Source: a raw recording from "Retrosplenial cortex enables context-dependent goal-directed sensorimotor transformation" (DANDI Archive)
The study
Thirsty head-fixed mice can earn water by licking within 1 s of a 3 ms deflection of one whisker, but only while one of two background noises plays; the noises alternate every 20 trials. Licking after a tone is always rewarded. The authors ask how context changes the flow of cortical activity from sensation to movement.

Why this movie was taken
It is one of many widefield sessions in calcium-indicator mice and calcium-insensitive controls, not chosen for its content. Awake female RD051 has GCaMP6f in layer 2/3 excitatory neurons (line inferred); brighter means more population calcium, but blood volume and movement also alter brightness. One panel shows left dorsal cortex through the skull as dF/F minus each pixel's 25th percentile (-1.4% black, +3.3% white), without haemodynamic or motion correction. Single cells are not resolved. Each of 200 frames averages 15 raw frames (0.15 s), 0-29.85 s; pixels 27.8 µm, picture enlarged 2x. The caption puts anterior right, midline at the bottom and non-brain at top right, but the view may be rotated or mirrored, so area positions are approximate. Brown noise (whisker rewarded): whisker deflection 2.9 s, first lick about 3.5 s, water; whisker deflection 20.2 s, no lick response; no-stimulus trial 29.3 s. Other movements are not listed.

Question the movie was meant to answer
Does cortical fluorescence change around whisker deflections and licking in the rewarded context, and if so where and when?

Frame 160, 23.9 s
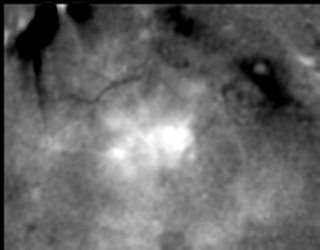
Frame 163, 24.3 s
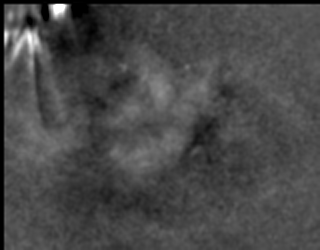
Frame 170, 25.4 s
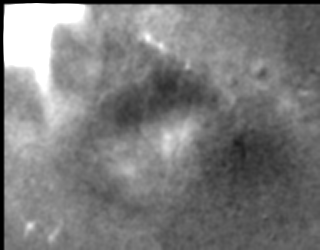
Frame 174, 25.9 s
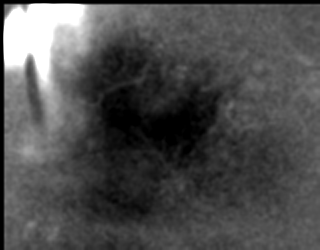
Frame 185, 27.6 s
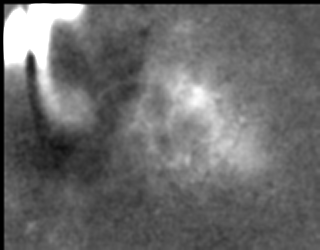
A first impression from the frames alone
The same central population activates during two brain displacements of opposite sign. Frames: at 23.9 s the posterior-lateral edge is dark and the anterior-lateral margin darkens. At 25.4-25.5 s the edge is saturated and the margin brightens. Overlapping central patches are bright in both cases, and the second outlasts the edge's return at 25.6 s. Inference: a pure displacement artefact should reverse with the direction of the shift, so the core of the patch is probably neuronal, with body-movement input that does not depend on how the brain moved. This internal control is stronger than timing alone.

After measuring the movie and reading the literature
One cortical patch brightens during two image shifts
A patch of one mouse's sensorimotor cortex brightened during two image shifts 1.4 seconds apart, the second starting in the reverse direction for a single frame; this is probably movement-linked brain activity, but one reversed event cannot prove it and blood or focus changes were not removed.

The decisive tests are missing or went against the strong claim. There is no body video, blood channel or raw image to register, and a new central rise accompanies only 1 of 3 reverse-sign shifts in this clip, against 6 of 7 of the other sign (chance 0.26). In the same mouse's other session rises accompany 3 of 11 shifts, which is chance, and none reaches the contrast seen here.

A head-fixed mouse that moves also shakes its brain in the image, so a bright patch may be activity or optics. What is seen is two compact brightenings in central cortex. The region reaches 2.32% at frame 160, falls below baseline, and reaches 1.43% at frame 171. Each patch is found with a mask drawn on the other. They share a peak position, but their half-height overlap is only a third, and similar patches are frequent in the clip.

The reversal is real at frame 169, where fine texture on the anterior-lateral margin is the most anti-correlated with frame 160 of all 200 frames (-0.51). At frames 170-171, when the patch is brightest, the texture is unrelated, then partly alike. The posterior edge does not return at 25.6 s; the margin does, and the patch falls with it. Because each frame averages 0.15 s, faster reversals may be mixed.

At frames 160 and 169 the core lies in the sign-preserving part of the signal (1.46 against 0.10), and displacement terms with squares leave most of event 2 unexplained, though at frame 160 the residual is as low as 0.40, near 1.2 SD. This argues against a linear shift artefact; it does not exclude focus, pressure or blood.

The GFP mouse is better evidence. In 0 of 2 movies does it show a compact patch at the site (contrast at most 0.31), despite larger texture disturbance, whereas 3 of 4 GCaMP movies exceed 0.8. Yet its mean core rises equal those here, and it is one animal.

Over the whole clip signed displacement predicts the signal better than unsigned (0.46 against 0.27); in the sister session neither predicts it. So the proposed control is not stronger than timing.

I favour movement-associated calcium mixed with blood and displacement signals (about 65%) for these two events in this session only. Body movement, cause and area identity are inferred. Hindlimb-linked cortical activity was already shown with body video (PMC7332290), and movement-related GFP signals are known (PMC12119086). The passages read of the source paper do not report it. What remains new is an untested idea with one event behind it.

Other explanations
1. Blood-volume change during movement, ~15%. For: GFP core rises 2.4-2.8% within 2-3 frames, as large as here; no correction. Against: GFP pattern is broad or midline/vessel weighted, compact contrast 4-7 times lower; one GFP mouse with its own vessels.
2. Even-order optics (focus, tilt, pressure) that brighten the centre for either shift, ~13%. For: sign reversal cannot exclude it; part of the contrast follows displacement. Against: squared regressors do not remove event 2; larger texture disturbance in GFP without a compact patch.
3. Linear displacement artefact alone, ~3%. For: 6 of 7 rises have one sign. Against: even/odd split at f160/f169 (1.46 vs 0.10), which depends on one reversed frame.
4. Frequent central activity coinciding with shifts by chance, ~4%. For: the same mouse's other session is at chance (3 of 11), reverse sign 1 of 3. Against: 6 of 7 same-sign rises vs 0.26 by chance in this clip.

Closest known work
NEAREST: PMC7332290 (opened, passages): head-fixed GCaMP6 mesoscale imaging in which hindlimb and face video signals correlate with hindlimb, facial and frontal cortex. Same: movement-linked central cortex activity. Differs: body video, no use of displacement sign. Left as new: only the idea of displacement sign as a control, supported by one event.
PMC12119086 (opened, passages): GFP changes comparable with activity sensors; brain motion at locomotion onset follows different kinetics. Same confound; V1/ACC, mostly two-photon with widefield GFP.
PMC10097678 (opened, passages): passive forelimb displacement activates sensory and motor cortex; movement imposed.
PMC8285666 (opened, passages): similar task, tdTomato signals smaller than RCaMP but positive in midline/frontal regions.
PMC13326863 (opened, passages): spontaneous whisking with whole-body twitches represented in auditory cortex.
PMC9518861 (search abstract only): two-channel motion correction.

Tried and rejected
Tests needed: true displacement vectors and raw registration (not possible, raw fluorescence absent); many reversed events (1 of 3 here, 0 of 5 other movies with a clean pair); body video and a haemodynamic channel (not available); GFP with matched motion (done by texture proxy).
Edge brightness as displacement meter rejected. Signed/unsigned regression did not show sign independence. Half-height segmentation failed at f171. Shape-only matching did not discriminate: GFP reaches r 0.75 at contrast 0.2. Texture component signs in the other animals are arbitrary and not aligned to this movie; in the same mouse they were set by margin brightness.
Could processing produce it? The 25th-percentile subtraction is a fixed offset per pixel and cannot create a transient. Averaging 15 raw frames (0.15 s) can mix two shift directions in one frame, blur f169-171 and hide ordering below 0.15 s. White clipping flattens f160 (11% of core) but not event 2 (0%). The 30 s excerpt limits reversed events to 3. dF/F without registration can turn displacement into brightness, the main unresolved risk.

